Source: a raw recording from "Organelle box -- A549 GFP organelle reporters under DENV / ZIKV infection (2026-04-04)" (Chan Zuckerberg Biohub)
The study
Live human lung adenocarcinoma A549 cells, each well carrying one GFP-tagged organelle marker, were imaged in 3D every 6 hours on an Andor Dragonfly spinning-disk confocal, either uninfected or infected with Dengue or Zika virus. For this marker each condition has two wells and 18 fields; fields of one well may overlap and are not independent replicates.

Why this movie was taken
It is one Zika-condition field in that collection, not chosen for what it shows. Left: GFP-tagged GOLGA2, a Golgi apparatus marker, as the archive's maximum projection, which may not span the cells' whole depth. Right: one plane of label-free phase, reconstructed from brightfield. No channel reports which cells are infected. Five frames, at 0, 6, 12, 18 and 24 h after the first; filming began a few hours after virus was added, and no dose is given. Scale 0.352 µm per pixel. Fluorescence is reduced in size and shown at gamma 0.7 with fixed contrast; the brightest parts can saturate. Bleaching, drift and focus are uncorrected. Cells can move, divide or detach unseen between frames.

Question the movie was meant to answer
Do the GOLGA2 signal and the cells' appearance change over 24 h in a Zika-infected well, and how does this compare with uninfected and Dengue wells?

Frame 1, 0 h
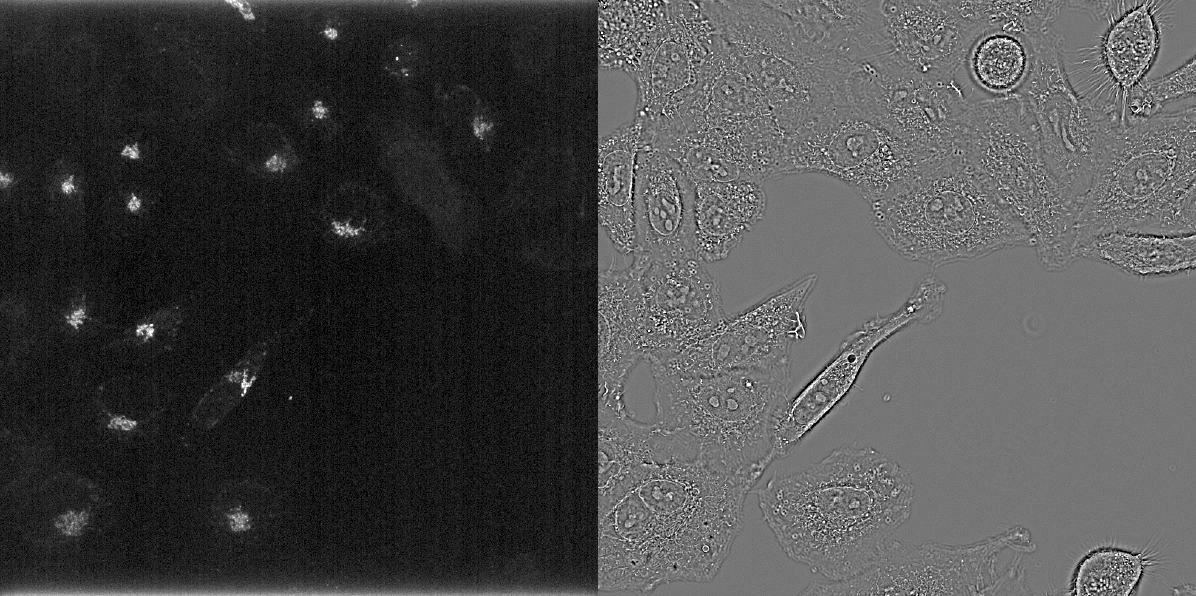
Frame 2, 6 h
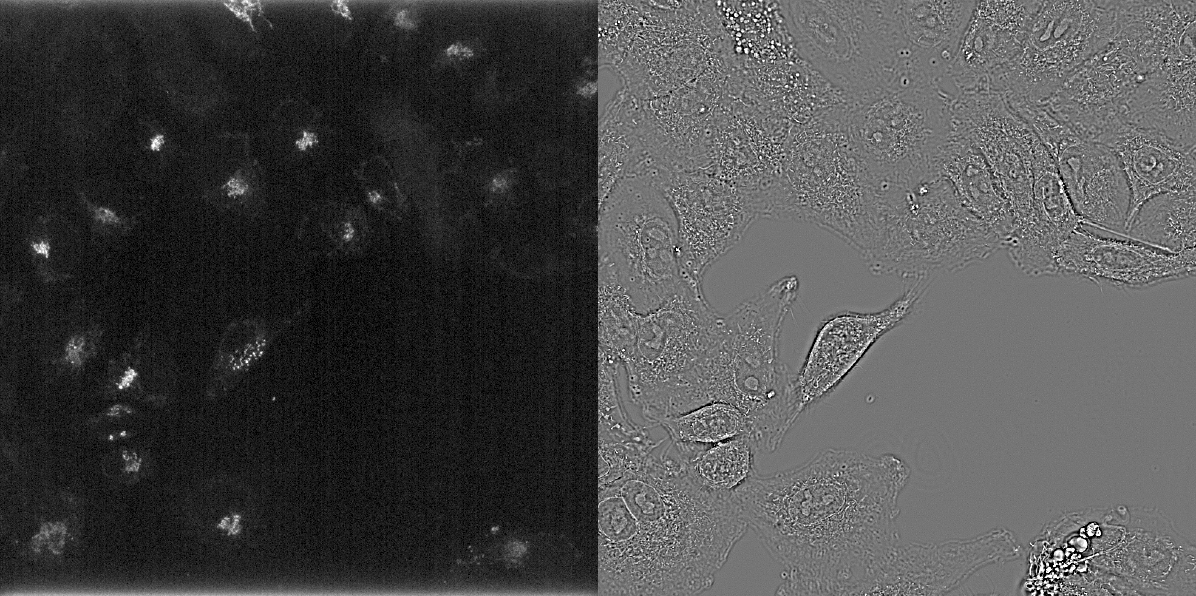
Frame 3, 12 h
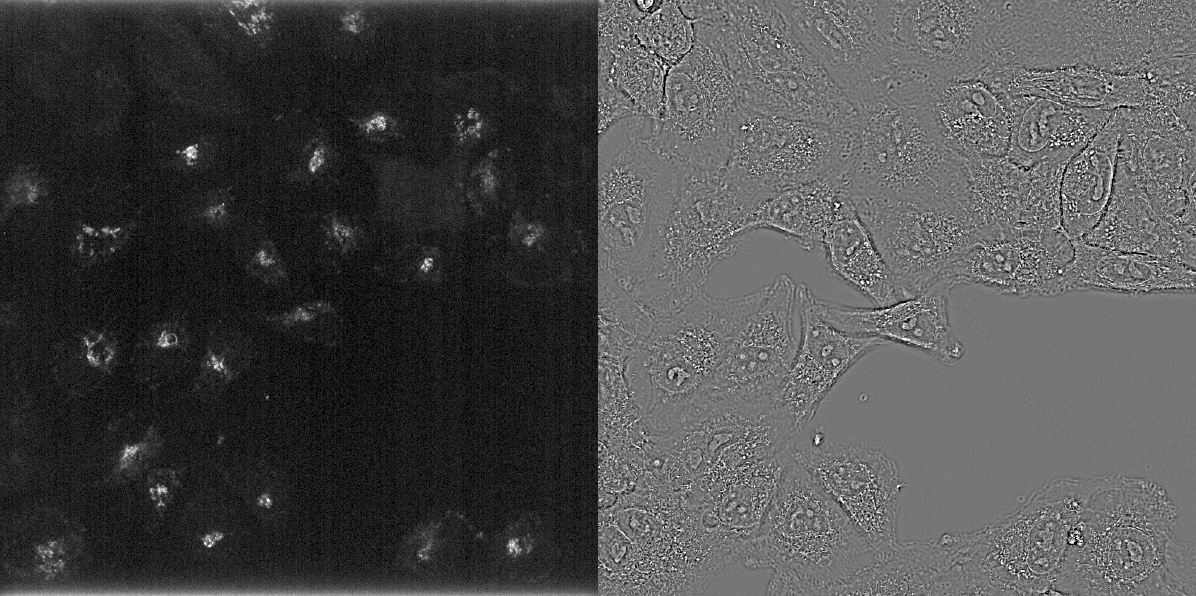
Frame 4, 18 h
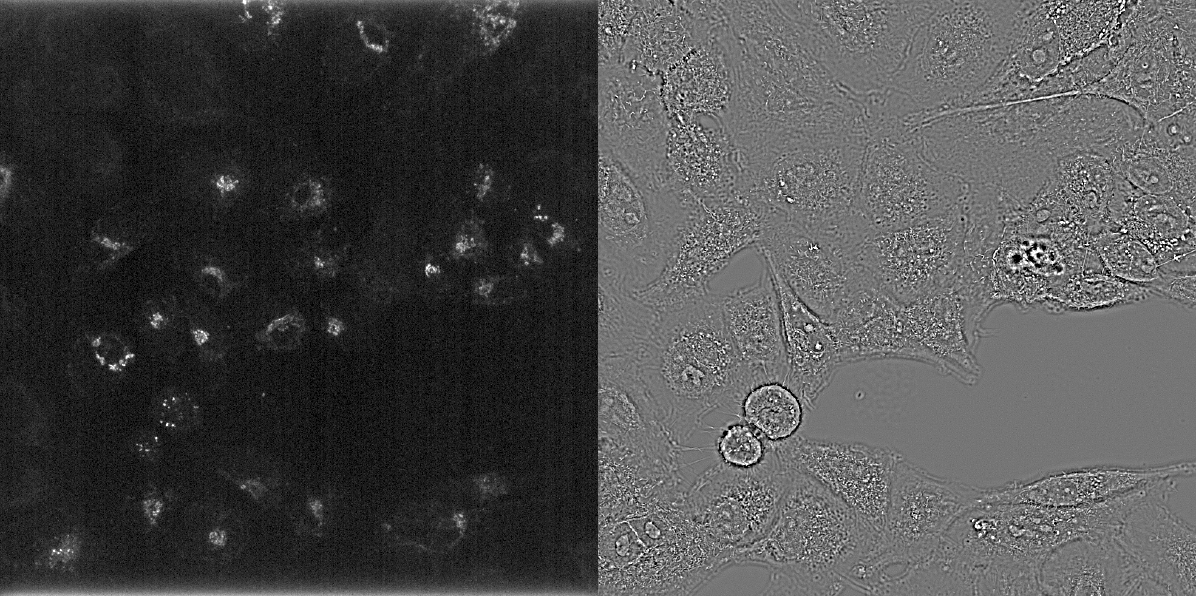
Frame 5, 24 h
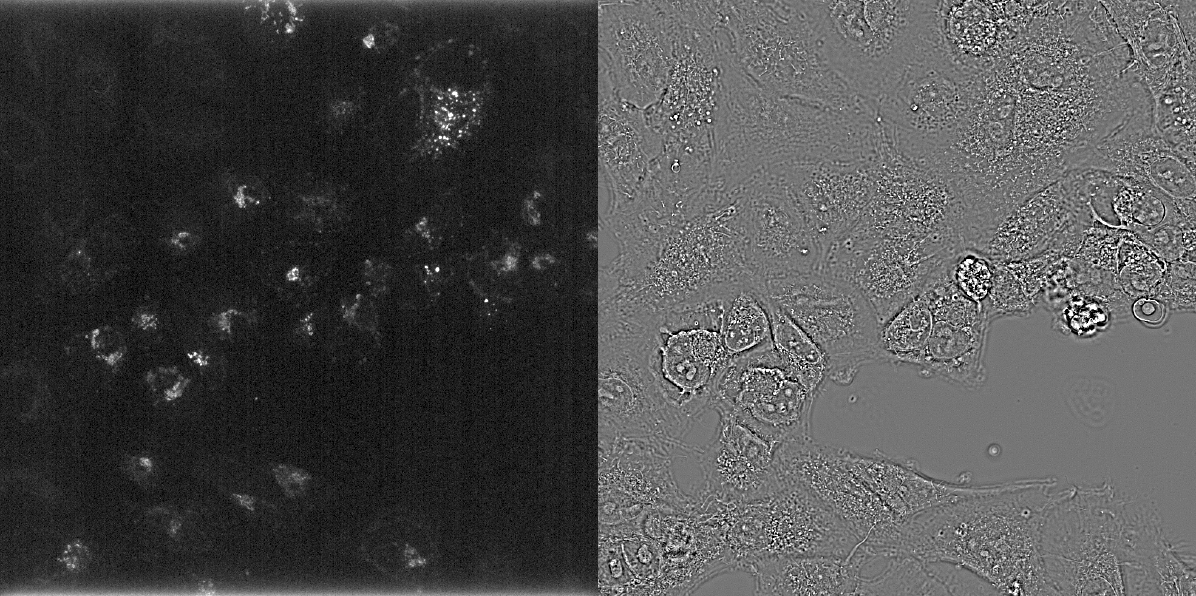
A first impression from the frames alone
A cell at a probable division site has an open Golgi and granular zone against an indented nucleus within 6 h. Seen: a round cell with scattered puncta at 18 h is replaced at almost the same place by an attached cell. At 24 h its GOLGA2 lies along a granular zone indenting the nucleus, forming a loose partial ring rather than a tight cluster. Known: after mitosis the stacks normally regather into a ribbon within hours. Inference: if this is the same cell, either a compartment survived division or it formed soon afterwards and the Golgi reassembled around it. Division might therefore pass viral compartments to daughters. Slow but normal reassembly is the simpler alternative.

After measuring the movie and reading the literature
Open Golgi ring seen after a possible division
In one Zika-exposed well, one of two touching round cells probably flattened within six hours into a cell whose Golgi forms a bright patch and a faint partial ring around a grainy zone against a dented nucleus, a look already described for Zika-infected cells, but neither its infection nor its division is proven.

The decisive tests could not be run. No channel reports infection, ER or DNA, and six hours pass unseen, so whether this cell was infected, had divided, or inherited anything is inferred. It is one cell.

What is seen: at 18 h two touching round cells hold scattered GOLGA2 puncta. At 24 h a flattened cell lies 4.5 µm from the larger one's main cluster, the next different cell being 21 µm away. Its GOLGA2 is a bright patch plus a dimmer partial ring around a granular zone, beside a dented nucleus. The probable sister has a compact Golgi and also granular cytoplasm.

The first reader's "loose ring rather than a tight cluster" is only half right. At 35% of peak brightness the Golgi is open (solidity 0.33, hull 82 µm²); at 50% it is compact (0.82, 24 µm²). Phase is one plane and GFP a projection, so enclosure of the zone in 3D is not shown.

Uninfected daughters were the proposed refutation. Of 12 presumed daughters from six pairs, none shows ring and dent together by eye. One, from a doubtful pair, comes near in shape numbers (0.44, 67 µm² at 35%). Slow normal reassembly is less likely but not excluded. Two other Zika pairs did not repeat the event.

Division is not clearly the cause. At 24 h, open Golgi objects are commoner across three Zika fields than three uninfected ones: 23/96 against 2/109, or 20/101 against 4/111 and 30/102 against 5/113 with thresholds scaled to each object. This is a field-level association over two wells per condition, with non-independent objects, and there was no Zika excess at 12 h. A neighbour attached at 12 and 18 h has a ring from 12 h.

The nearest paper opened describes this form in infected cells: a perinuclear Zika viroplasm, a bean-shaped nucleus, and GM130, the same protein as GOLGA2, around and within it (PMC8699624). PMC13517270 agrees. Captions and text were read, not figures. What remains new is only the timing after a possible division.

Even that is doubtful. The two round cells differ 1.74-fold in area, against at most 1.33-fold in five uninfected pairs, and 2.5-fold in GFP, so they may be unrelated cells that rounded up and re-spread. I put an infected cell with a known compartment at about 50%, and compartment inheritance at about 6%. Imaging every few minutes with viral and DNA reporters would be needed.

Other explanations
Probabilities are for the main cause.
1. The two were not sisters: rounded or sick cells (infected or not) that re-spread, or mitotic slippage, about 25%. For: size ratio 1.74 against 1.11-1.33 in 5 uninfected pairs, GFP ratio 2.5. A daughter-like pair was already near this site at 6 h. Against: scattered puncta and retraction fibres resemble uninfected pairs. It could also be true together with infection.
2. Slow but normal reassembly, about 15%. For: division could have been 0-6 h earlier; a compact bright patch is present with a dim remainder; uninfected F2 is similar in shape numbers. Against: nucleus and nucleoli re-formed; compact probable sister; 10 of 10 daughters from clear uninfected pairs are less open at fixed and 35% thresholds, but not at 50%.
3. A neighbour moved in, about 7%. Against: next candidate 21 µm away.
4. Projection or display, about 3% for the whole appearance: GFP is a maximum projection and phase is one plane, so the ring could combine Golgi at several depths and need not enclose the zone in 3D. It cannot readily create the dented nucleus. Gamma and fixed contrast make the dim ring look stronger.

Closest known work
Nearest: PMC8699624 (passages opened; figures not seen). ZIKV in SNB19 cells forms a toroidal ER-derived viroplasm by 24 h, the nucleus becomes bean-shaped beside it, and the Fig. 3g' caption describes GM130 (=GOLGA2) at its core and surrounding it; the few infected cells in mitosis had normal spindles and cytokinesis. Same: Golgi and nuclear shape. Left as new: only the timing, one possible post-division A549 cell, unproven. 
PMC13517270 (passages opened): the Golgi in infected cells disperses onto the compartment surface and/or core; similar with NS3 alone. No daughter-cell data in passages read. 
PMC10754076 (passages opened): live imaging of ER clusters merging into a perinuclear compartment from about 16 to 28 h after infection; no daughter-cell data in passages read. 
PMC13288479 (abstract and passages opened): ZIKV and WNV vesicles cluster on one side of the nucleus, including in A549. 
PMC8648732 (passages opened): GM130 expands or disperses in DENV/ZIKV infection. 
PMC5180086, PMC9093132 (abstracts only, not opened): ZIKV mitotic defects in neural progenitors. 
Searches for inheritance of compartments through division found nothing on flaviviruses; the search covers titles and abstracts only.

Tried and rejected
Global phase registration gave unusable shifts. Optimal assignment mislinked split fragments and cells that left, so only local distances are used. Radius of gyration did not separate the cell from uninfected ones (88th percentile). A fixed threshold could by itself lower solidity in dimmer Zika Golgi (median peak at 24 h 0.28-0.33 against 0.42-0.47), so per-object thresholds were added: the field-level difference survived, the single cell's openness did not at 50%. The earlier claims that openness rises only at 24 h and that the ring neighbour never rounded up were dropped: at 50% of peak the excess is already there at 18 h (26/105 against 4/98), and that neighbour is partly rounded at 24 h. A blebbing Zika pair was left out as probably dying.

